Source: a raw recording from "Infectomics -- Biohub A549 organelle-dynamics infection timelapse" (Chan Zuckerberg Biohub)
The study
Live A549 human lung adenocarcinoma cells carrying fluorescent reporters are imaged in 3D over time on a combined label-free and light-sheet microscope (Mantis), to record organelle dynamics with and without virus. With this marker the archive holds 30 Zika fields (five wells) and 6 uninfected fields (one well).

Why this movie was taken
It is one field of the collection, well A3, Zika virus at MOI 5; it was not chosen for what it shows. Left panel: fluorescence, green = TOMM20 (mitochondria), magenta = pAL17 (viral infection reporter). From general knowledge, not the record, flavivirus sensors of this kind are anchored in the endoplasmic reticulum and move into the nucleus once the viral protease cuts them. Right panel: label-free phase of the same field, one plane. 61 frames, 30 min apart, 5 h to 35 h after infection (taking the archive's 'hours post perturbation' as the first frame); 0.227 µm per pixel. Fluorescence is a projection that may miss part of the cells' depth, shown with gamma 0.7 and fixed contrast; the brightest parts can saturate. Bleaching, drift and focus are uncorrected.

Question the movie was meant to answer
Do the mitochondria, the reporter's brightness and location, and the cells' shape and number change over these hours, and if so when and in which cells?

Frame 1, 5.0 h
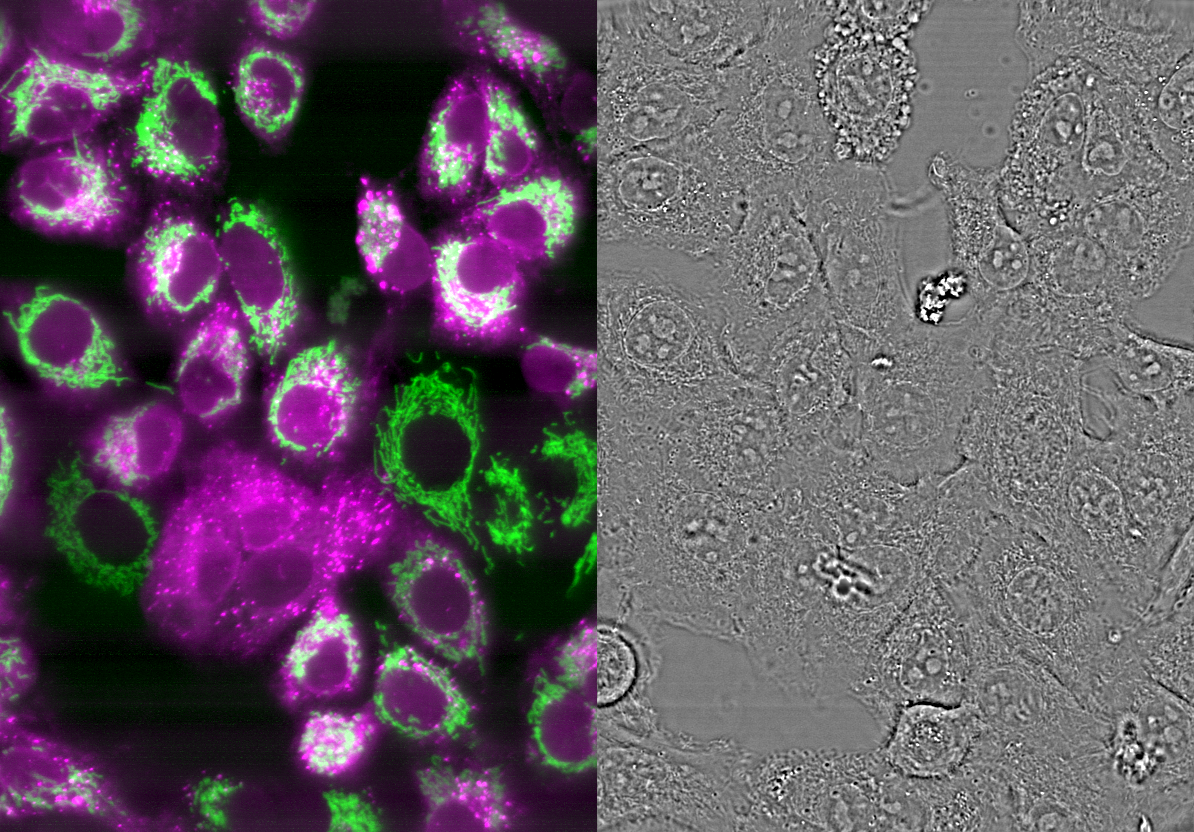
These are A549 lung epithelial cells five hours after Zika was added, and most still look like a healthy, spread layer. TOMM20, an import receptor in the mitochondrial outer membrane, outlines networks wrapped around the nuclei. They range from long filaments in the large cell lacking pAL17 signal to denser, shorter-looking mitochondria in several neighbours. Phase shows intact nuclei with nucleoli, a few open gaps, one rounded cell at the edge and one cell packed with granules or vesicles.

In other work, Zika translates its polyprotein on the ER, where NS2B-NS3 protease cuts it and replication compartments form. If pAL17 works like similar sensors (PMC9640912), that protease would free it to enter the nucleus. Yet many nuclei already carry diffuse pAL17, alongside cytoplasmic puncta. Uninfected wells of the same experiment show equally bright diffuse nuclei and similar puncta at this hour, so both belong to the reporter's baseline (leakage, background cleavage or overexpression; the puncta may be lysosomes or aggregates). Nuclear signal alone therefore cannot identify infected cells; a rise within the same cell would be more telling.

Expression also varies: at least two cells have TOMM20 but dark nuclei, while a central group has strong pAL17 and almost no TOMM20. Cells of the first kind occur in uninfected wells too, so they probably lack the reporter and could be infected without showing it. The movie tests whether reporter, mitochondria and cell shape change together as infection advances.

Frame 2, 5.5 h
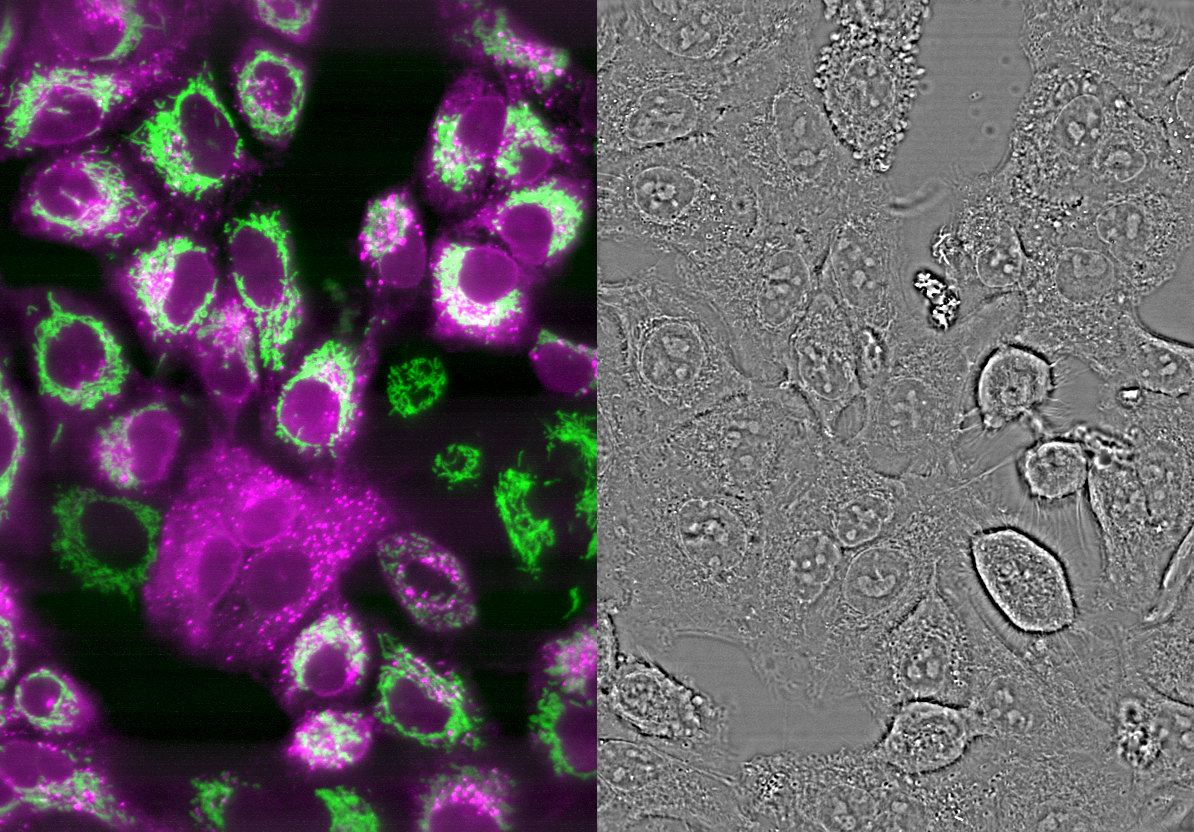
Cells in one patch of the layer have abruptly rounded up to divide. The large, pAL17-dark cell with long filaments is gone in its spread form; two compact TOMM20-positive cells now lie in its place, still touching through a narrow bridge in phase, while its TOMM20-only neighbour remains spread beside them. They are therefore most likely its two daughters, at or just after cytokinesis. The pAL17-positive cell below has shrunk to a smooth spindle whose bounded nuclear pAL17 is gone, leaving a central zone that excludes mitochondria and reporter, as expected in mitosis. In phase all three have sharp edges, with fine strands crossing newly bare substrate, probably retraction fibres left as the cells pulled in while still attached.

Within half an hour the large cell has gone from a flat interphase form to two compact cells, so mitotic rounding here is fast and opens gaps in the layer without any infection. Mitochondria remain threadlike, with no sign of wholesale fragmentation or death, and the TOMM20-only pair still lacks pAL17 signal.

Conversely, the rounded cell at the gap's edge appears to have spread into it. No cell shows a clear nuclear pAL17 rise.

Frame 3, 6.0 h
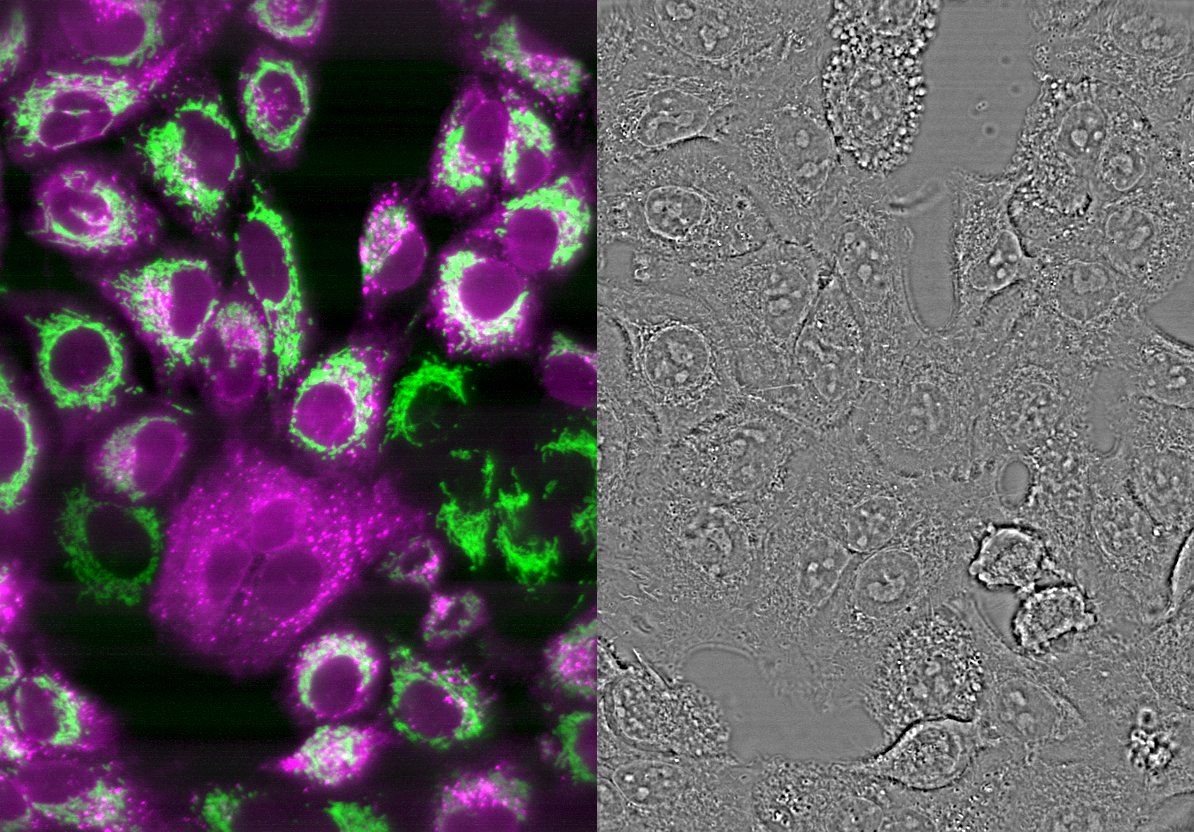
The layer is still proliferating. The smooth, pAL17-positive spindle cell has split into two small, adjacent cells with ruffled or blebbing edges in phase, as expected just after cytokinesis. Both carry TOMM20-labelled mitochondria and pAL17 puncta, so division distributed both between the daughters. The mother's smooth rim, retraction fibres and central zone empty of mitochondria are confirmed as mitotic rounding.

The compact TOMM20-only pair has flattened within half an hour, refilling most of the bare substrate, with their mitochondria spread into crescents and tufts, as daughters of the large cell should. Retraction fibres normally guide this respreading along the mother's old footprint.

Neither division shows an infection effect: the TOMM20-only pair remains without pAL17 signal, and no established nucleus clearly brightens. A pAL17-positive cell can still complete mitosis, so its signal here does not mark a cell in terminal decline.

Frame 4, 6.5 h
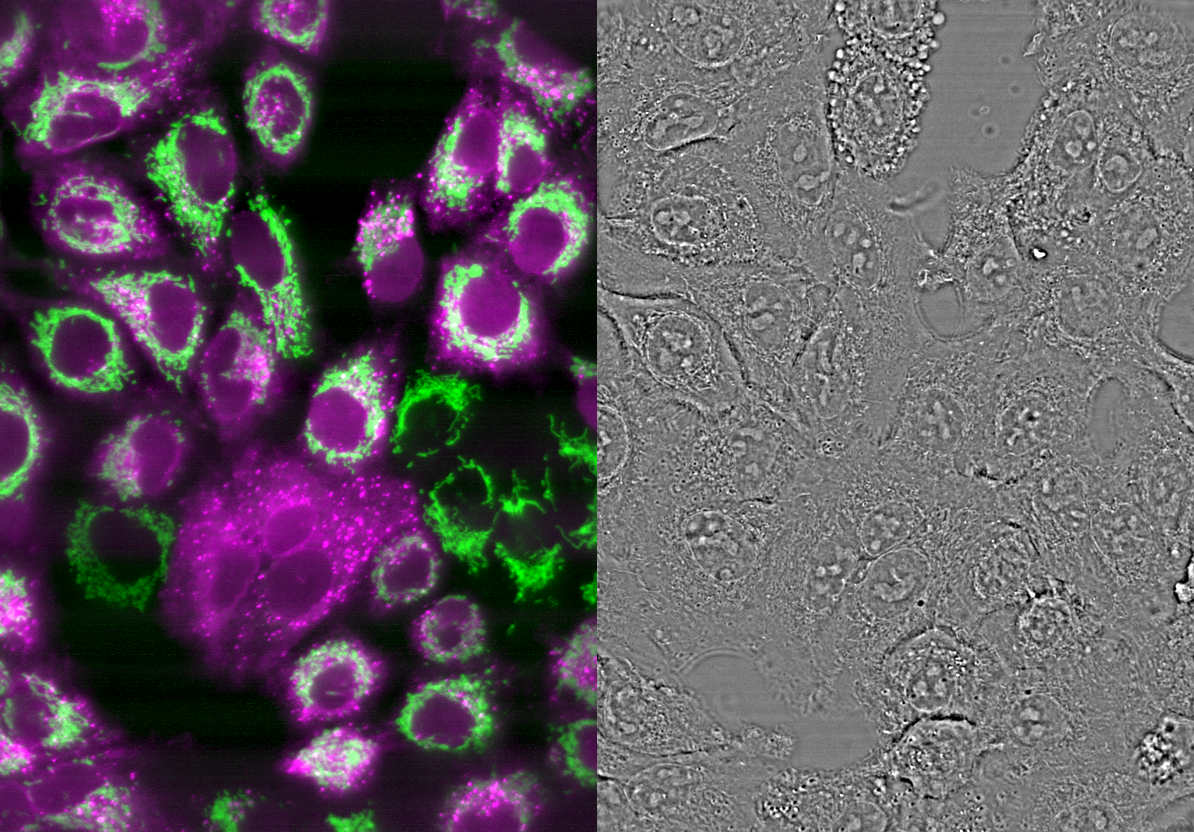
The newly divided cells are returning to interphase and the layer is closing its gaps. The two pAL17-positive daughters have lost most of their ruffled edges: the upper one has flattened enough to show its nucleus in phase, while the lower is still rougher. Their mitochondria, clumped half an hour ago, now ring each nucleus, and the lower nucleus has regained weak, diffuse pAL17 signal. That probably reflects import of soluble reporter once the nuclear envelope re-formed, so a nuclear rise soon after mitosis should not be scored as infection.

The TOMM20-only daughters have drawn their mitochondria around the nuclei too, with long filaments reaching outward, and remain pAL17-dark.

A pAL17-positive cell beside the upper gap has spread across it, leaving a small enclosed hole; the lower gap has also narrowed.

The TOMM20-poor central group shows more conspicuous puncta, though focus could contribute, and its nuclei gain no clear signal. Nothing yet points to a viral effect.

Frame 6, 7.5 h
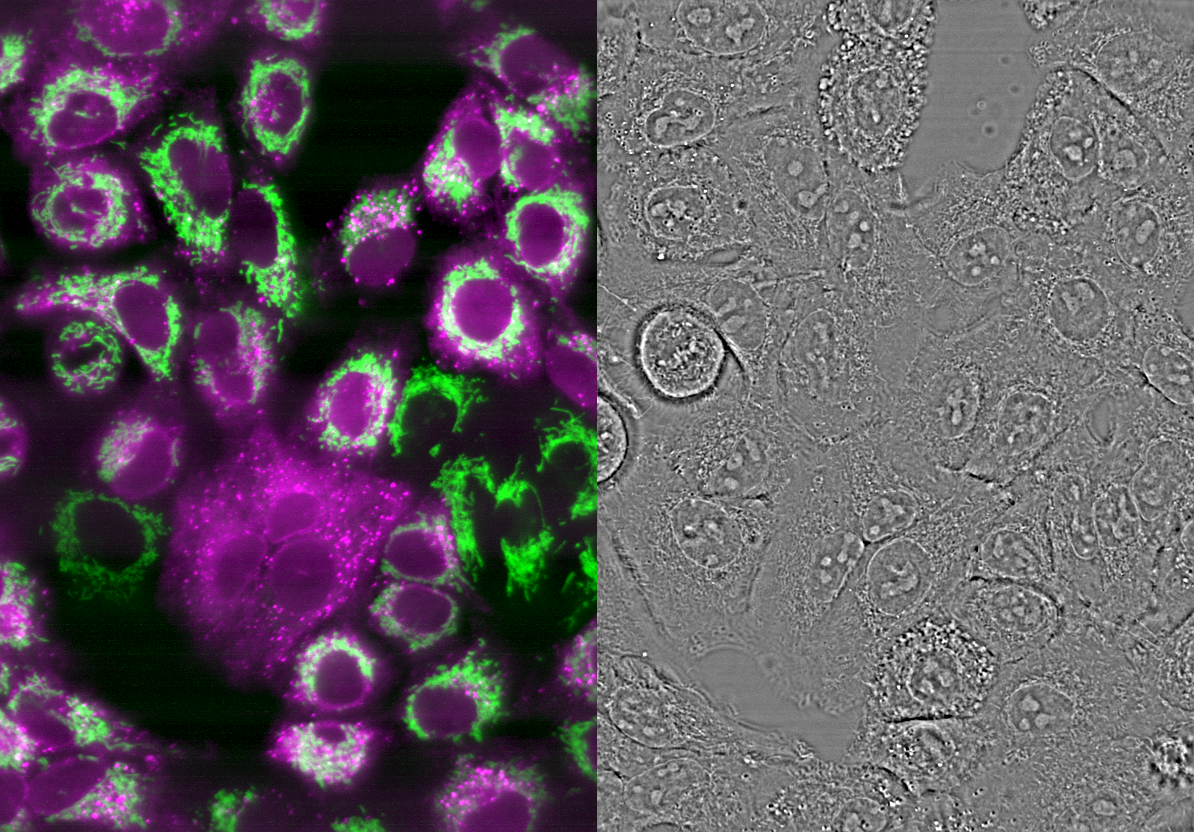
Two more cells round up, one of them clearly entering mitosis. The TOMM20-rich cell at the left of the layer still has a ring of mitochondria and a diffuse pAL17 nucleus at 7.0 h. By 7.5 h it is a compact sphere with a sharp phase rim and central clumps, probably condensed chromosomes. Its mitochondria have become separate threads toward the periphery, and the bounded nuclear pAL17 signal is gone, as expected if nuclear envelope breakdown releases soluble reporter. Threadlike mitochondria and a smooth rim argue against death. The cell at the left edge has rounded too, probably also for mitosis, but is only partly in view.

The earlier pAL17-positive daughters have flattened and enlarged, and both nuclei show diffuse pAL17. This strengthens post-mitotic import as the explanation.

The small hole by the upper gap has closed, as the cell beside it spread. A pAL17-positive cell near the lower gap now has a more granular or blebbed margin in phase, but it keeps its mitochondrial ring and nucleus, so infection cannot be inferred.

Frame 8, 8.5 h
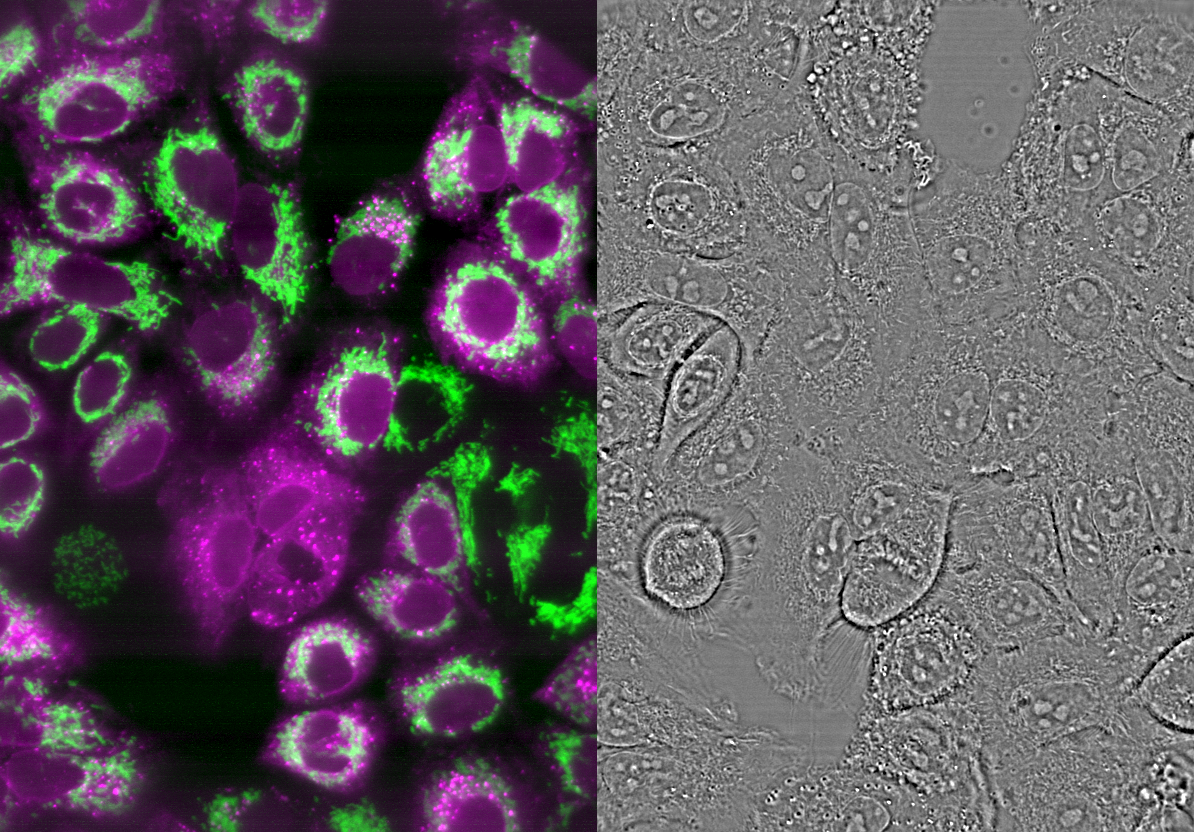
The layer is still dividing, and both cells rounded at 7.5 h have completed mitosis, which confirms the left-edge cell's rounding as mitotic. Each had become a pair of daughters by 8.0 h. By 8.5 h their mitochondria form tight rings around nuclei with diffuse pAL17, again fitting reporter re-entry after division.

Two more cells follow. One of the central, TOMM20-poor cells has contracted, leaving probable retraction fibres, and phase shows a bar that is probably its metaphase plate. Its bounded nuclear pAL17 has given way to cytoplasmic signal around a dark zone, as expected if the envelope has opened and chromosomes and spindle exclude the reporter. Its two neighbours keep intact nuclei, arguing against a shared syncytium.

The dim TOMM20-only cell has also rounded within half an hour. Its perinuclear network is now short, scattered pieces, fitting mitotic fission rather than viral damage. No lasting rise in nuclear pAL17 is evident.

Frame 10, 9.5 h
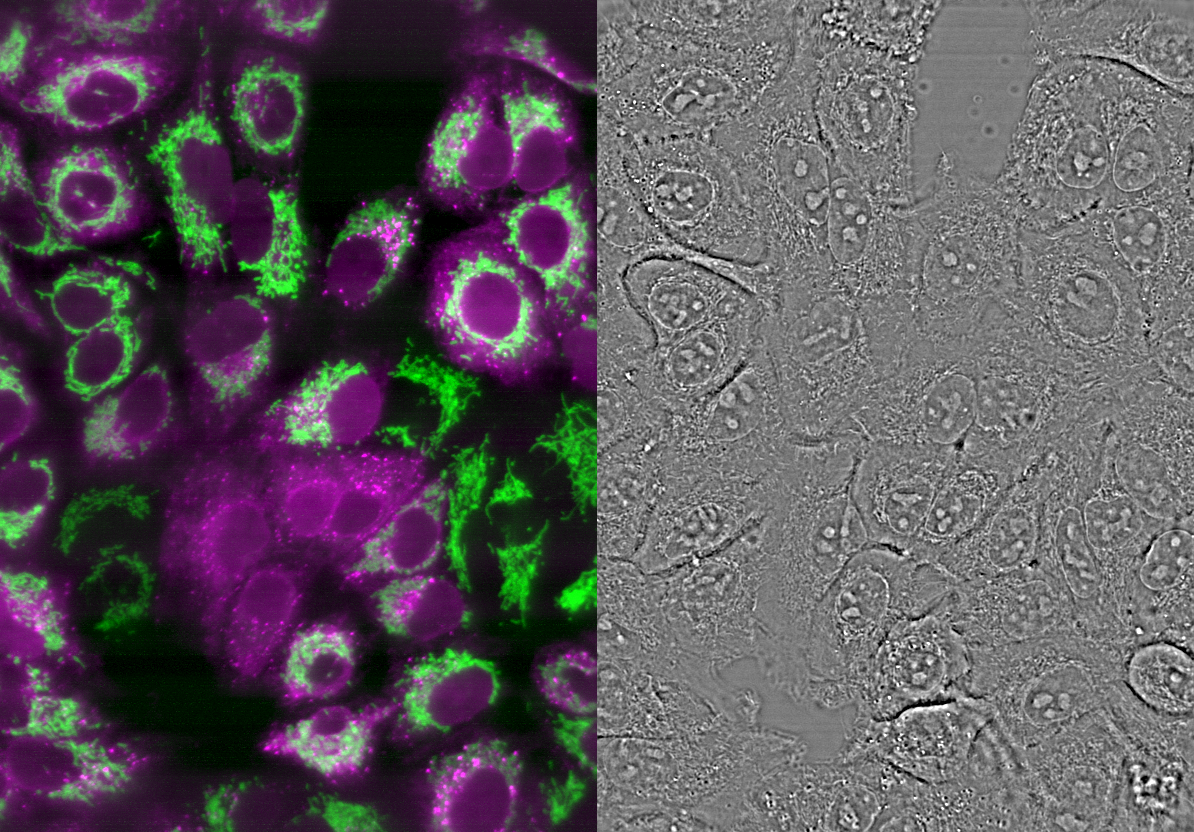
The layer is still dividing, and both cells that rounded at 8.5 h have produced daughters by 9.0 h. In the central TOMM20-poor cell the daughters parted across the phase bar, supporting a metaphase plate. Each has a bounded nucleus containing pAL17 again, and the lower daughter has spread toward the lower gap, which is shrinking. Puncta now look denser in the upper daughter, so their inheritance may be uneven.

These central nuclei have a faint pAL17 rim, fitting reporter in the nuclear envelope and ER; nucleoplasmic signal could be a cleaved or soluble fraction.

The dim TOMM20-only cell's daughters have re-formed perinuclear mitochondria within half an hour and spread them into crescents by 9.5 h, so the scattered pieces were a reversible mitotic state. Both remain pAL17-dark.

In the cell above the central group, mitochondria have shifted from a near-ring to one side of the nucleus. Polarisation during movement is likely; early ER remodelling by virus cannot be excluded, but no nuclear pAL17 rise accompanies it.

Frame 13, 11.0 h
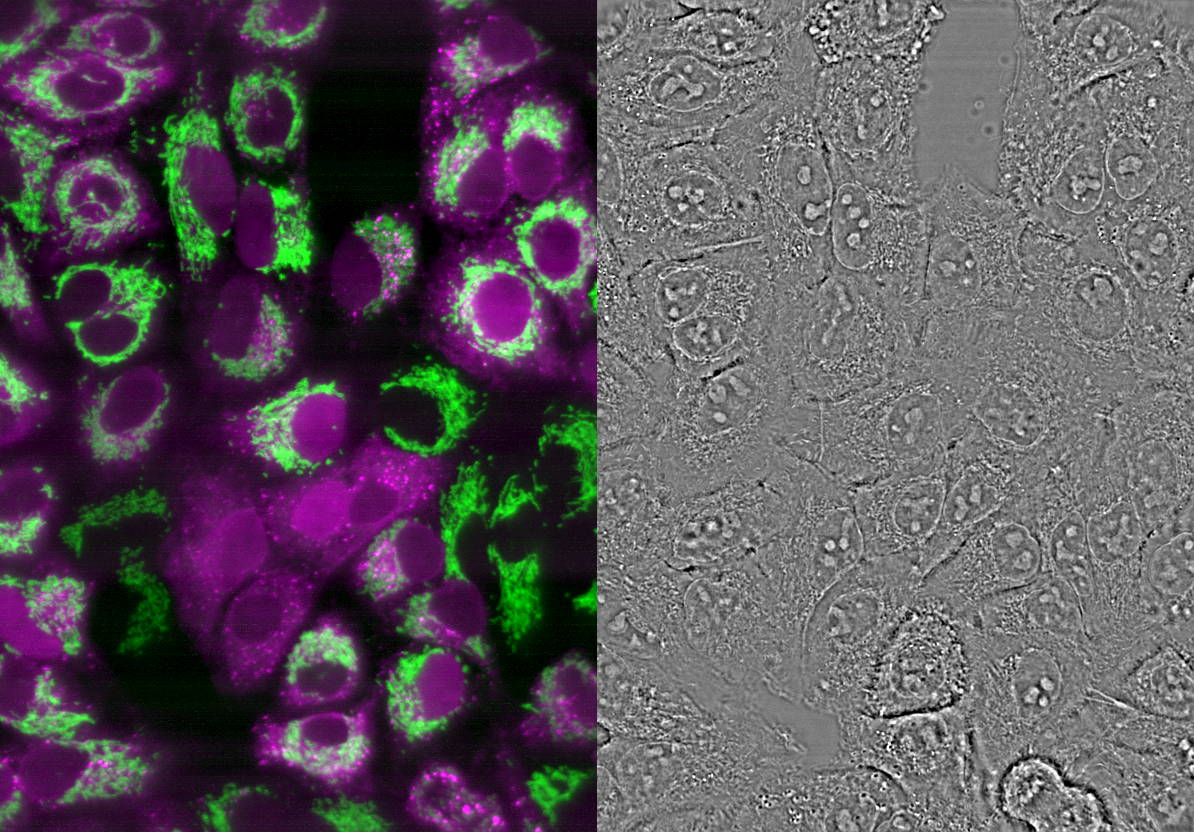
One cell may now be showing the first within-cell rise in nuclear pAL17. In the central TOMM20-poor group, the left nucleus of the upper touching pair brightens by about a third from 9.5 to 11.0 h, its rim lost in the diffuse signal, while its partner stays dim. Reporter cleavage could cause this. Post-mitotic import cannot: this nucleus sat intact beside the dividing cell at 8.5 h, and it is the dim partner that is the new daughter. Cell overlap remains possible; persistence will be the test.

Division continues: near the lower edge a spread pAL17-positive cell has become a ruffled, two-lobed body without a bounded nuclear signal, probably in cytokinesis. Cells that rounded at the upper edge have flattened again.

The pAL17-positive cell by the lower gap is more compact, its margin strongly granular or blebbed. Its mitochondria covered the nucleus, then drew into a cap beside an irregular, pAL17-poor nucleus. Stress, retraction or infection could explain this; retained TOMM20 structure argues against completed death. Near the lower edge another cell's mitochondrial ring has become one-sided while its nucleus is at most slightly brighter, so polarity alone remains weak evidence of virus.

